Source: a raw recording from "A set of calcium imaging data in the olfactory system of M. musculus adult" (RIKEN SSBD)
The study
The collection holds in vivo two-photon GCaMP recordings from the adult mouse olfactory system (sensory neurons, their axon terminals in glomeruli, mitral/tufted cells), made to compare activity during nasal airflow and during odors at several dilutions.

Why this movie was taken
It is one full-field odor trial among many, not chosen for what it shows. The mouse is alive and tracheotomized, with artificial sniffing (one cycle per 0.6 s, inferred). GCaMP3, brighter when calcium rises, reports mitral/tufted cells (dendrites in glomeruli, inferred). Odor: methyl benzoate, 1:100 (inferred from the file name); stimulus times are not recorded, and onset near 55 s is inferred from signal timing in sampled trials of the series. Both panels show the same 509 x 509 µm field (1.99 µm per pixel). Left: fluorescence in gray. Right: dF/F against the mean of 48-53 s; black no change, red to yellow to white increase, blue to cyan decrease. 88 frames, 0.429 s apart, cover 39.9-77.3 s of an 81 s recording. A 3-frame running mean and 4 µm blur soften detail; motion and bleaching are uncorrected. Single sniffs are not resolved, and fast flicker or banding may be aliasing.

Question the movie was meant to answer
Does calcium signal in this field change around the odor period, and if so where, when and in which direction?

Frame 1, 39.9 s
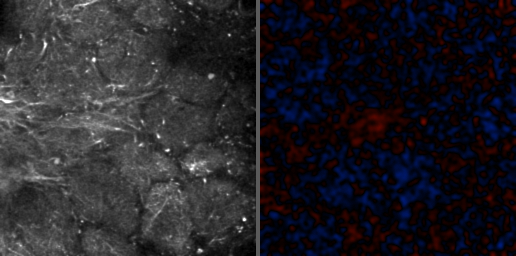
This is the glomerular layer of a living mouse's olfactory bulb, where rounded neuropil territories roughly 100 µm across, the glomeruli, are packed side by side. From other work, each glomerulus collects axons from sensory neurons expressing one odorant receptor. Those axons release glutamate onto the apical dendritic tufts of mitral and tufted cells, while periglomerular and other local interneurons inhibit both the terminals and the tufts. GCaMP3, here probably in mitral/tufted dendrites, brightens when depolarization and synaptic input let calcium in. Its resting fluorescence outlines the glomeruli; the brighter strands crossing them may be dendrites or other fibres, which this image cannot settle.

Methyl benzoate should drive only the glomeruli whose receptors bind it, and inhibition could lower calcium in others. Artificial sniffing also matters, because airflow alone can excite sensory neurons mechanically and give the tufts rhythmic input.

About 15 s before the inferred odor onset, the network is near its resting state. Most glomeruli differ from their 48-53 s reference by only weak, patchy fluctuations. One glomerulus-sized patch near the middle of the field sits slightly higher, perhaps from spontaneous or airflow-driven activity, although slight tissue movement beneath the nearby bright strands could produce the same small difference.

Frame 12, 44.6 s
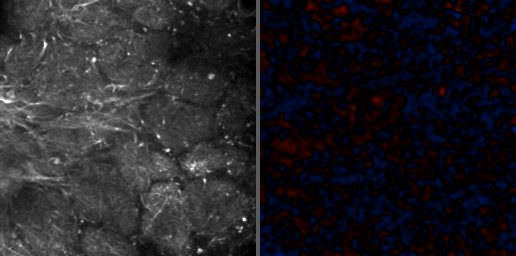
Before the inferred odor onset, single glomeruli flicker weakly and at different times. Around 40.8 s, one at the lower edge of the field rises slightly. At 41.6 s a round glomerulus in the upper middle brightens across nearly its whole territory, then fades within about a second. By 42.5 s the brightly textured glomerulus lower down has risen, and it too declines over the next second or so. By 44.6 s the network is again close to its reference.

Changes that fill a glomerulus and stop near its border suggest shared activity among its dendritic tufts. In bulb slices, gap junctions and glutamate spillover synchronize tufts of one glomerulus. Spontaneous bursts or airflow-driven input could start these events, but aliased sniff rhythm could also produce some flicker.

A small glomerulus beside the upper one dips at 41.6-42.5 s; lateral inhibition is possible, but so is a higher reference level. The central patch seen earlier had gone by 40.8 s, so it was transient, whatever its cause.

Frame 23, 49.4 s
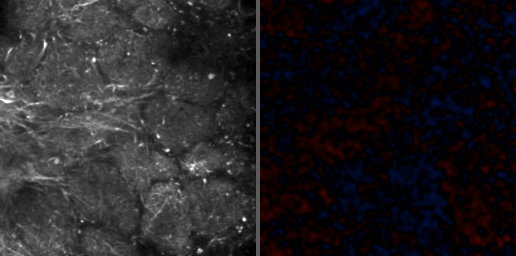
The glomerular network stays near baseline, with no sustained rise or fall before the inferred odor onset. The clearest fluctuation returns to the brightly textured glomerulus seen earlier: its calcium signal is slightly up at 45.5 s, lower at 46.3 s, up again at 46.8 s, down at 47.6 s, up at 48.5 s and down at 49.4 s. Its larger neighbour toward the edge of the field is slightly raised at 46.3 and 49.4 s, when the textured one is low.

These swings are only 2-3%, but their spacing of about 1.5 s is the slow beat expected when 0.6 s sniffs are sampled every 0.429 s, and the 3-frame averaging shrinks a 0.6 s rhythm about fivefold. They are therefore probably sniff-locked, airflow-driven input, with neighbouring glomeruli at opposite phases; bulb projection neurons do lock to the sniff at diverging phases in other work (PMC7378796). That replaces slow bursting as the reading for this pair, but not for the upper glomerulus's rise at 41.6 s, which has not repeated. Alternation between neighbours could also involve lateral inhibition, which this recording cannot separate. The faint rise among the crossing fibres at 49.4 s could be movement or a sniff rhythm of their own.

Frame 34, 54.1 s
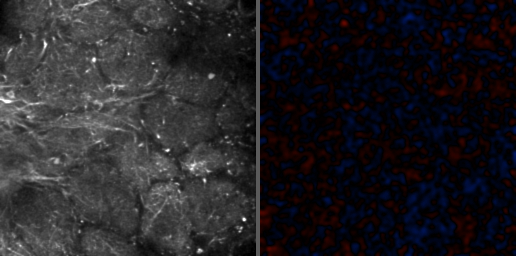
Mitral/tufted tufts are still in their pre-odor state: by 54.1 s no glomerulus has a sustained calcium change, as expected if the odor arrives near 55 s. Much of this interval also forms the reference, so average change is held near zero and only fluctuations can show.

The brightly textured glomerulus continues its rhythm, low at 49.4 s, clearly raised across its territory at 50.2 s, then weakly low again at 51.1, 52.4 and 54.1 s. This spacing, again roughly 1.5 s, supports aliased sniff-locked input. Its larger neighbour is slightly low at 50.2 s, so their opposite phase repeats; different input timing or lateral inhibition could cause it.

A round glomerulus beside the crossing fibres brightens at 51.1 s and has faded by 51.9 s. Its confined rise suggests a brief synchronized tuft event, spontaneous or airflow-driven. The faint, widespread dip at 52.4-53.2 s crosses glomerular borders, making tissue movement or drift at least as likely as coordinated inhibition.

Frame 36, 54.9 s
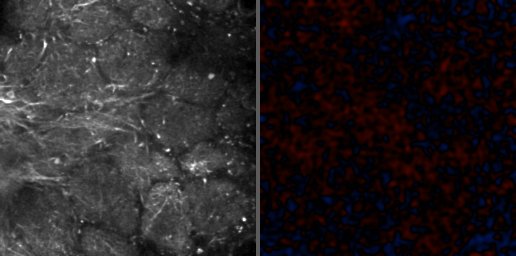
At about the inferred odor onset, calcium signal begins a weak, broad rise, but no glomerulus yet shows a strong odor response. By 54.9 s the rise spans the crossing fibres and several neighbouring territories in the middle of the field, while the large round glomerulus beside the fibres stays near or slightly below reference. This partial border suggests that some tufts, or fibres over them, are changing while that glomerulus is not.

Early sensory input could produce this pattern, and temporal averaging could let a slightly later response show already. A sniff-linked fluctuation or a small movement of the bright fibres is equally plausible at this size, so persistence will be the test.

The brightly textured glomerulus goes from low at 54.1 s to weakly raised at 54.5 s, together with tissue just above it, then becomes patchy at 54.9 s. This resembles its earlier flicker, so it is not evidence for odor drive.

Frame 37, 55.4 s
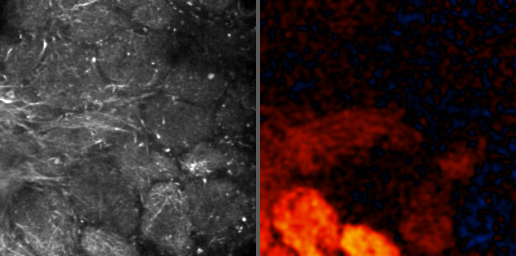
Methyl benzoate has probably reached the nose, because the mitral/tufted network switches from flicker to a strong, selective calcium rise within one frame. Two neighbouring glomeruli at the lower edge of the field respond most, and their tufts also brighten in the raw fluorescence, exposing dendritic branches. Tissue at the adjacent corner rises too. The large glomerulus directly beside these two stays near baseline, so the border follows glomerular territory. This fits receptor-specific sensory axons releasing glutamate onto the tufts, and movement cannot easily explain it. Temporal averaging blurs true onset by about a frame.

The rise along the crossing fibres persists and strengthens, favouring real activity over the passing fluctuation considered at 54.9 s; active dendrites or out-of-focus signal could contribute. The brightly textured glomerulus and a small granular one above it rise weakly. The textured one's outer neighbour dips slightly, perhaps from lateral inhibition, but their earlier opposite-phase flicker looked similar.

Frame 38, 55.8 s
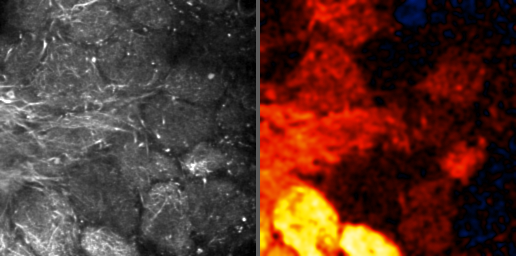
Methyl benzoate now drives a wider but still selective set of glomeruli. The two leading glomeruli climb steeply, to about 85-100% above reference, and their tufts brighten further in the raw fluorescence. Glomeruli at the upper edge and just above the crossing fibres, one on the opposite side and the small granular one rise more weakly, by about 10-30%, while silent territories remain between them. Probably their receptors bind this odor less well, so their sensory axons release glutamate more weakly or later; the running mean prevents a precise latency.

The fibre region strengthens in strand-like streaks without paired decreases, which favours calcium entering active dendrites over movement, although out-of-focus signal may contribute. The large glomerulus between this region and the leading pair stays near baseline, so the activity is not simply spreading through adjacent tissue.

The textured glomerulus reaches about 10%, beyond its pre-odor swings, so it is probably starting a weak odor response. A small glomerulus at the upper edge lies slightly below reference within its own territory, but no lower than it dipped at 41.6 s, so this is only weak evidence for interneuron-mediated inhibition.

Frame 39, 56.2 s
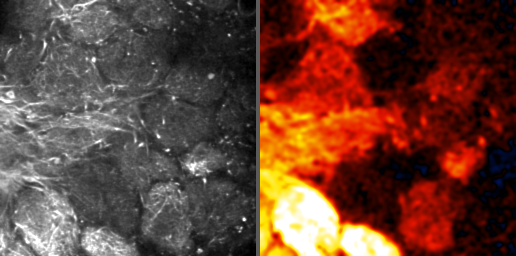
The two leading glomeruli keep accumulating calcium, and their tufts brighten again in the raw fluorescence. Odor-driven glutamate release is probably continuing over successive sniffs, each adding calcium before the last has cleared. Both are now near the top of the dF/F scale, so further growth would show only in the raw fluorescence.

Recruitment differs among the others. The upper-edge glomerulus strengthens clearly, from about 18% to 45%, and the fibre region intensifies along its strands. The textured glomerulus doubles to about 20% across its whole territory, well beyond its pre-odor swings, suggesting a weaker odor response with its sniff rhythm riding on it. The weak rise on the opposite side continues, but tissue around it rises too, so its border is less distinct and part of the signal may come from outside that glomerulus.

The large glomerulus beside the leading pair still stays near baseline, at about 6%. The upper-edge dip has vanished, so it was not sustained inhibition. Small dips beside the granular glomerulus remain within flicker.

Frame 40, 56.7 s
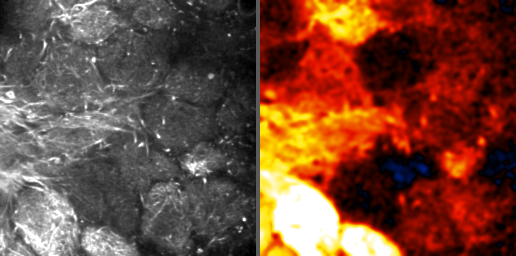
The strongly driven glomeruli keep gaining calcium, a later group joins them, and one territory among them falls below reference. The upper-edge glomerulus nears 75%, and the fibre region and the small granular glomerulus strengthen again, so the latter's steady climb looks like a genuine odor response. The leading pair is capped on the dF/F scale, but tufts in the larger member still brighten in the raw fluorescence.

The textured glomerulus's outer neighbour jumps from about 4% to 19%, roughly 1.3 s after the first responses, and a small second glomerulus at the upper edge climbs from near reference to about 18%. Weaker receptor binding, slow odor build-up or release from inhibition could delay them. The textured glomerulus itself eases from about 21% to 15%, still well above reference, which fits a sustained weak response with a sniff-linked swing on top.

The dim glomerulus between the fibres and the granular one now dips across a larger part of its territory. Odor-recruited interneurons could be suppressing its tufts, but weaker sensory release is at least as likely: in dual imaging, suppressed mitral/tufted calcium nearly always came with suppressed glutamate input (PMC8059884). It is still shallow and needs to persist.

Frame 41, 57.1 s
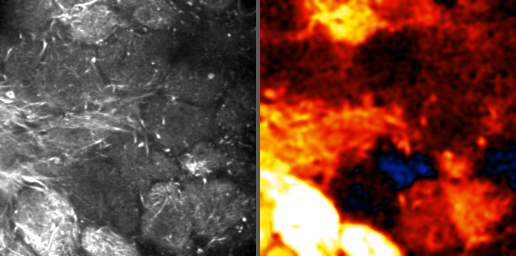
The odor-driven pattern is becoming more uneven, as the earliest weak responders lose calcium while later ones gain it. The leading pair remains at the top of the dF/F scale and the upper-edge glomerulus peaks near 77%. The territory just above the crossing fibres, however, loses more than half of its rise in one step, from about 28% to 13%, and the fibre region and granular glomerulus weaken by about a fifth. Rapid sensory adaptation, a falling phase of the sniff-locked drive or recruited inhibition could explain this, and aliasing could exaggerate it.

The textured glomerulus's outer neighbour doubles again to about 39%, far beyond its earlier flicker, and the small second glomerulus at the upper edge reaches about 27%. The textured one recovers to about 22%, so neighbours with opposite phases before the odor now rise together.

The dip between the fibres and the granular glomerulus deepens to about 6% below reference and fills more of its territory. This persistence strengthens the case for real suppression, by interneurons or by reduced sensory input. Small low patches appear in the large glomerulus beside the leading pair, but as a whole it is still near reference.

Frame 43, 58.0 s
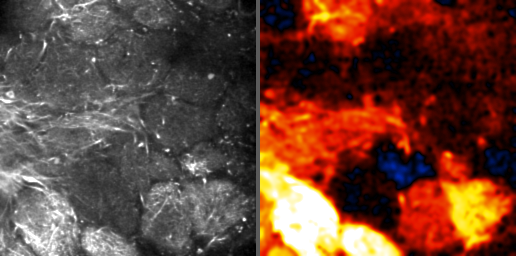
The odor response is redistributing: a late-recruited glomerulus is gaining calcium while early responders lose it. The textured glomerulus's outer neighbour climbs at each step, from about 39% at 57.1 s to 75% at 58.0 s, and its tufts brighten in the raw fluorescence. Its rise fills the territory and stops sharply at the textured glomerulus, which reaches only about 30%, so the two seem to receive separate input. The climb began near 56.7 s, about 1.3 s after the first responses, and is too sustained for the earlier flicker. Weaker odor binding, slow odor build-up or release from inhibition could explain the delay.

The upper-edge glomerulus, at its peak at 57.1 s, loses nearly half of its calcium rise, its small neighbour along the edge fades with it, the fibre region weakens, and the leading pair begins to drop off the top of the scale at its margins. Sensory adaptation, presynaptic inhibition or falling odor delivery are candidates, though the late rise argues against a simple field-wide loss of drive.

The dip between fibres and granular glomerulus persists without deepening much, fitting sustained inhibition or reduced input.

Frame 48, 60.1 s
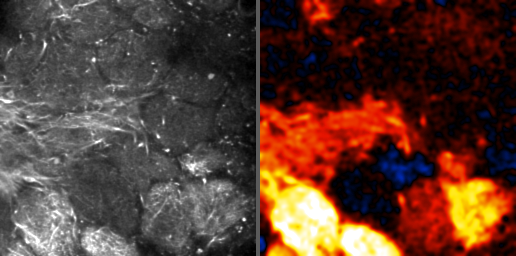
The odor response is separating into transient and sustained glomeruli. The upper-edge glomerulus loses most of its remaining calcium between 58.0 and 58.8 s and is near reference by 59.2 s, except for a small strand-like patch at the field edge; its small neighbour along the edge fades over the same second. That fall, more than half within 0.9 s, suggests their tufts lost most of their drive, through adaptation, presynaptic inhibition or a weakly binding receptor. It also shows that GCaMP3 can clear within about a second here.

The late glomerulus instead levels off high, peaking near 84% at 59.2 s, and the leading pair fades only slowly, its saturated area shrinking most in the larger member. With the indicator able to fall so fast next door, these tufts are probably still being driven. The textured glomerulus also stays 20-30% above reference, its sniff-linked swings superimposed.

The fibre region declines little after 58.8 s, following the leading pair's slower course rather than the upper-edge glomerulus's. Its dendrites may belong to sustained glomeruli, but out-of-focus signal remains possible. The dip beside the granular glomerulus persists. Low patches spread across the large glomerulus next to the leading pair, but its average is only about 1% below reference, so suppression there is not yet established.

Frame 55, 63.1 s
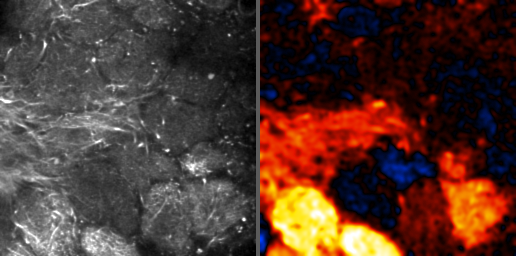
The odor response is now winding down slowly, and the sustained glomeruli lose calcium at different rates. The late glomerulus holds near 75% until about 61.0 s, then falls to about 52%, while the larger leading glomerulus drops out of saturation across almost all of its territory. Both remain well above reference, so their tufts are probably still driven, more weakly through sensory adaptation, presynaptic inhibition or falling odor; the fast fall of the upper-edge glomerulus earlier makes indicator decay a minor factor. The textured glomerulus fades from about 22% to 13% over the same seconds, in uneven steps.

The fibre region and small granular glomerulus barely change. My suggestion at 60.1 s that the fibres follow the leading pair is therefore weakened, as is simple out-of-focus spill from that pair; these dendrites may have separate, longer-lasting drive.

The dip beside the granular glomerulus persists at 6-8% below reference, consistent with sustained inhibition or reduced input. The upper-edge glomerulus that responded early and briefly now sits 2-4% below reference, so its tufts may be suppressed or adapted after their burst. Similar faint dips spread across other quiet regions, so bleaching or drift could also contribute.

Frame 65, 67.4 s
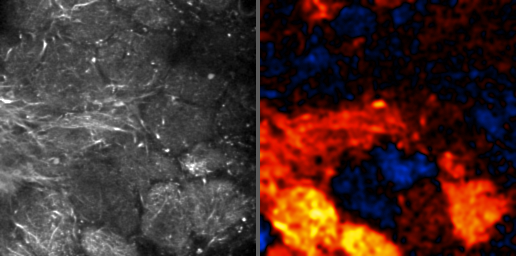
The odor response keeps fading slowly, but the sustained tufts have not switched off. Between 63.1 and 66.9 s the larger leading glomerulus declines gradually, from about 100% to 72%, and the late one from 52% to about 41%. The smaller leading glomerulus stays near 100% longest, then drops to about 62% within one frame at 67.4 s, the first abrupt loss among the strong responders. The fibre region and the granular glomerulus weaken only slightly. The upper-edge transient cleared within a couple of seconds, so indicator decay cannot hold these signals up; lingering odor or prolonged tuft activity is likely, but the stimulus end is unknown.

The dip beside the granular glomerulus does not recover as excitation wanes, and low patches fill more of the adjacent large one. The early upper-edge responder also stays about 4-5% below reference within its rounded border. Lasting inhibition or reduced input fits these confined dips better than uniform bleaching, though drift may add to them.

The textured glomerulus alternates, higher at 64.0 and 65.3 s and lower at 66.1 and 67.4 s, and its outer neighbour now swings mostly with it rather than against it. Their sniff-locked drive probably continues beneath the fade, with the odor having shifted the neighbour's phase.

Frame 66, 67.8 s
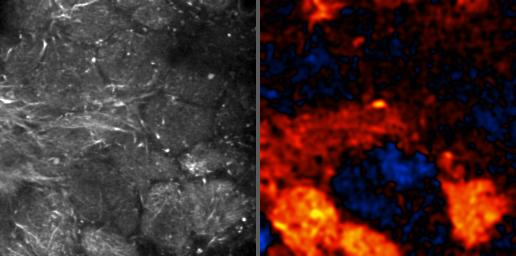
The sustained response loses calcium faster in some tufts than in others. Within one frame both leading glomeruli dim across their territories, the fibre region weakens along most of its length, and the granular glomerulus weakens too, while the late glomerulus holds at about 44%. This argues against a field-wide brightness change. Odor drive to the leading tufts may be falling, or they may be caught at a lower sniff phase. The fibres now drop together with the pair, which again allows a shared source: common odor drive, connected dendrites or out-of-focus signal.

The textured glomerulus slips from about 9% to reference along with the leading pair while its outer neighbour holds, so it is more likely losing odor drive than repeating the pre-odor alternation.

The early upper-edge responder, about 4% below reference through the later odor period, returns to reference in this same step. Its timing with the fall of the others fits release from odor-driven inhibition or an off-response better than a random movement. The dip beside the granular glomerulus persists, so suppression or reduced input there does not end with the first loss of excitation.

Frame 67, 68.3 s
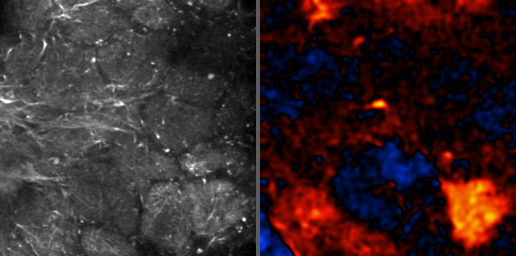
Odor drive to the early responders is probably ending. Both leading glomeruli lose more than half of their remaining calcium in a single further step, after seconds of gradual fading, and their tufts dim in the raw fluorescence. The fibre region and the granular glomerulus fall with them, to near reference. Odor removal would explain this synchronous drop, with the running mean spreading an even sharper fall. Its continuation weakens the sniff-phase reading at 67.8 s. The shared timing fits common odor drive, connected dendrites or out-of-focus signal.

Other tufts instead gain calcium. The late glomerulus rises from about 44% to 51% across its whole territory, and the small second glomerulus at the upper edge, near reference during the later odor period, brightens by about 12%. These tufts may be released from inhibition as neighbours quieten, or may be starting an off-response; both rises are modest so far. The textured glomerulus stays near reference.

The dip beside the granular glomerulus and in the adjacent large one persists, so any suppression outlasts the strong excitation; slow drift could contribute. Corner tissue beside the leading pair slips just below reference.

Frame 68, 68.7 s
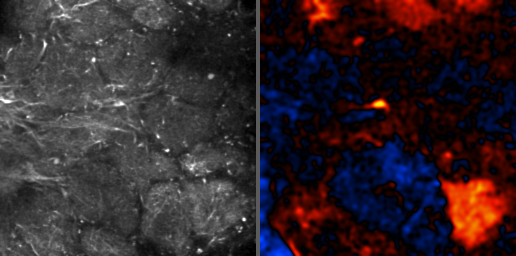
Odor-driven excitation of the early responders is collapsing. Both leading glomeruli fall again, to about a tenth above reference, leaving patchy remnants, and the crossing fibres beside them reach reference. This continuing, shared fall strengthens the case for odor removal, though I still cannot separate connected dendrites from out-of-focus signal. Corner tissue beside the pair drops further below reference.

The late glomerulus falls back from about 51% to 42%, so its rise at 68.3 s was a brief bump; it remains well above its neighbours, as lingering drive would allow. The small second glomerulus at the upper edge brightens to about 20% across its territory. It was close to reference through the later odor period and is separate from the larger early responder beside it, which is only marginally raised. Its rise recurs at the same moment in two repeat trials of this odor in this field, which favours an odor-off response over chance sniff phase or movement; some neurons around glomeruli do respond to odor offset (PMC3578271). Release from inhibition is one possible source.

Low signal now fills more of the large glomerulus beside the leading pair, and the textured one slips slightly below reference. Lingering inhibition, or loss of weak excitation or overlying glow, could unmask these dips.

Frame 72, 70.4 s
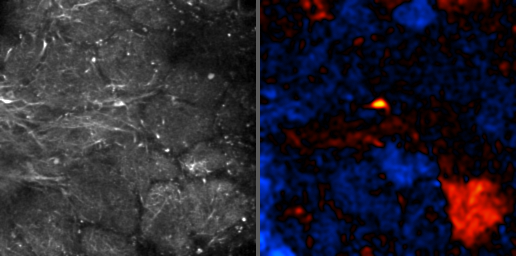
Most odor-evoked excitation has now ended, leaving one glomerulus clearly active. The leading pair loses most of its remaining calcium by 69.6 s and is down to small patches by 70.4 s, supporting odor removal. The late glomerulus declines from about 42% to 27%, still filled to its border, so its tufts probably receive lingering excitation that is waning.

The small upper-edge glomerulus reverses: about 20% up at 68.7 s, near reference by 69.6 s and about 14% below it by 70.4 s, with its tufts dimmer in the raw image. Its off-rise therefore passes into suppression within two seconds. The same reversal occurs in two repeat trials, so inhibition or reduced sensory input explains it better than sniff phase or movement. Corner tissue beside the leading pair also falls 14-20% below reference, as if strongly driven tissue undershoots after odor.

The crossing fibres average close to reference, with only thin raised strands left; slight displacement of bright fibres could produce these, so renewed activity there is not established. The dip beside the granular glomerulus deepens to about 13% below reference. Faint decreases of a few percent now cross many borders, so bleaching or drift adds a little to it, but much less than this confined fall.

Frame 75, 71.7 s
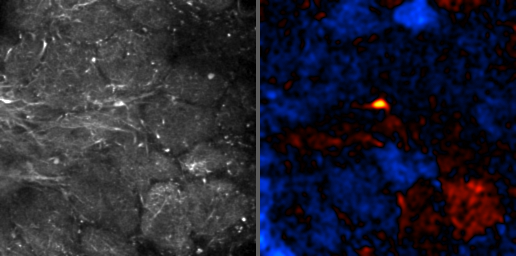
The last clearly active glomerulus is now losing its drive. Calcium in the late glomerulus's tufts falls at each step, from about 27% at 70.4 s to 11% by 71.7 s. The fall covers the whole territory, so these tufts are probably losing shared excitation, perhaps as residual odor clears; it is slower than the collapse of the leading pair, so indicator decay alone would not set its pace.

The textured glomerulus beside it moves the other way, from slightly below reference to weakly raised by 71.3 s, and holds there. Recovery from its own post-odor low or release from inhibition by its neighbour would fit, but the rise is no larger than its earlier sniff-linked swings. A thin raised rim along its inner border could reflect slight movement.

The small upper-edge glomerulus deepens to about 22% below reference, still confined to its rounded territory. It has now outlasted the 1.5 s beat, which favours post-odor suppression or reduced input over sniff phase, and the larger early responder beside it is about 10% low as well. The dip beside the granular glomerulus persists, as does low signal in the corner by the leading pair, while the fibres lie near reference apart from thin strands.

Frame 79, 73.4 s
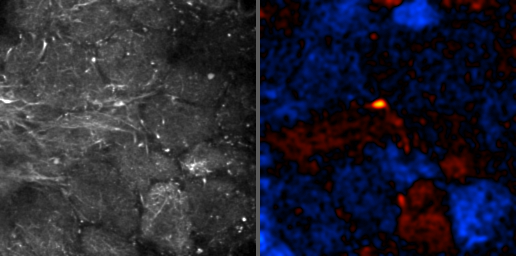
The late glomerulus does not merely lose its odor drive: its tufts swing into suppression. Calcium falls from raised at 71.7 s to patchy by 72.1 s and below reference across nearly the whole territory by 73.0 s, then reaches about 15% below by 73.4 s. Residual odor clearing and GCaMP3 decay would only return it to baseline, so resting or airflow-driven activity has probably dropped too. Recruited interneurons, presynaptic inhibition, sensory-neuron fatigue or afterhyperpolarization could do this; after longer odor exposure, reduced mitral/tufted responses were traced to reduced peripheral input (PMC4585128).

The textured glomerulus rises to about 9% across its territory at 72.6-73.0 s and eases slightly by 73.4 s. It has stayed raised for about two seconds, longer than the 1.5 s beat, so its mean level has shifted upward. Recovery past its own brief post-odor low or release from its neighbour's inhibition could each explain this. The sharp opposite changes argue against bleaching, though a focus shift could contribute.

The small granular glomerulus strengthens at 73.4 s and the fibre signal broadens weakly, while the small upper-edge glomerulus, at about 20% below reference, and the dip beside the granular one persist.

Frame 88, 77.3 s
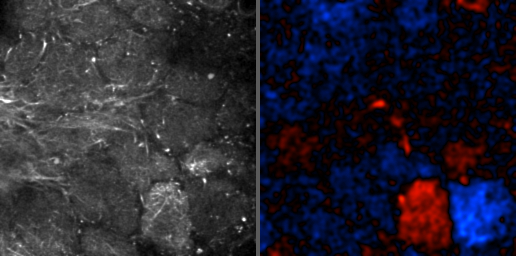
Odor-related excitation gives way to uneven recovery: several suppressed territories drift back toward reference, but the late glomerulus does not. Its tufts settle about 21% below reference and stay flat there, so the loss lasts more than four seconds. The slow alternation it showed before odor is absent too, which suggests that its airflow-driven input has gone quiet. Sensory-neuron fatigue or recruited inhibition fits this better than a brief afterhyperpolarization.

The textured glomerulus rides on a raised level, high near 74.3 s, weaker at 75.2 s, partly restored at 76.0 s, then about 17% up across its whole territory in the last frame at 77.3 s. This spacing still suits aliased sniff-locked input, but the last jump exceeds its pre-odor swings and is seen in only one frame. Its neighbour barely changes meanwhile, so release from that neighbour's inhibition cannot explain these swings; spontaneous bursting or stronger airflow-driven input is possible.

The small upper-edge dip eases from about 20% to 8% below reference and the one beside the granular glomerulus becomes shallower, suggesting waning suppression, while the larger early upper-edge responder stays about 8-10% low. Corner tissue near the leading pair also recovers from below reference. The fibre signal fades after 74.7 s to a patch at its outer end.

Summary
Sensory axons release glutamate onto mitral/tufted tufts within glomeruli, while local interneurons restrain both. GCaMP3 reports the resulting calcium balance. Until about 54 s a few glomeruli flickered on a 1.5 s beat that sniff aliasing explains, while others showed single brief rises off that beat. At 55.4 s two neighbouring glomeruli at the lower edge rose abruptly, saturating the dF/F scale within about 1.5 s, and weaker responders followed, including an upper-edge glomerulus, the crossing fibres and the textured glomerulus (20-30%). A late glomerulus climbed from about 56.7 s to 84% at 59.2 s as the upper-edge one faded. A territory between the fibres and the granular glomerulus fell below reference from 56.7 s and stayed low, through inhibition or reduced input. The leading pair declined slowly, then collapsed between about 67.4 and 70.4 s, probably at odor removal. A small upper-edge glomerulus then brightened briefly (20% at 68.7 s) before falling about 22% below reference. The late glomerulus outlasted the leading pair, fell below reference by 73.0 s and stayed near -21%, without its former beat.

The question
Yes: calcium changes around the inferred odor period, in both directions and in specific glomeruli. The 55.4 s frame shows the selective onset, and 58.0 s shows strong increases beside a confined decrease. By 68.7 s the leading pair has collapsed, the late glomerulus stays high and a small upper-edge one brightens; by 73.4 s the late glomerulus lies below reference. Two repeat trials in the same field reproduce the onset, late recruitment, off-rise and undershoots. Shallow decreases of a few percent remain uncertain, because quiet tissue drifts by about 2-3% late in the recording; the dip by the granular glomerulus and the upper-edge and late undershoots exceed that. The movie cannot prove methyl benzoate as the cause: stimulus times are unrecorded and no air-only trial is available. The capped scale and running mean limit amplitude and latency.

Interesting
1. The late glomerulus starts about 1.3 s after the leading pair, outlasts it, then drops below reference. A receptor with weaker odor binding, or delayed inhibition followed by sensory fatigue, could explain this. The sequence is clear and repeats across three trials; its cause is uncertain. Trials across dilutions, with sensory-terminal imaging, would show whether timing and undershoot arise before the tufts.

2. The territory beside the granular glomerulus stays low from 56.7 s, reaching about 13% below reference after its neighbours' excitation ends. Lateral inhibition is plausible, but in dual imaging suppressed mitral/tufted calcium nearly always came with suppressed glutamate input (PMC8059884). The dip is probably real, given its stable border and its return in both repeats. Glutamate imaging, plus local GABA-receptor block or interneuron silencing, would test its source.

3. Before odor, the textured glomerulus and its late neighbour beat at opposite phases; during odor they beat together, and afterwards only the textured one still does. All three trials agree, so the odor probably shifts the neighbour's sniff phase by about half a cycle and then silences its airflow-driven rhythm. Because the rhythm is aliased, its absolute sniff timing is unknown. Faster imaging with recorded sniffs, changed sniff rates and paused airflow would test this.

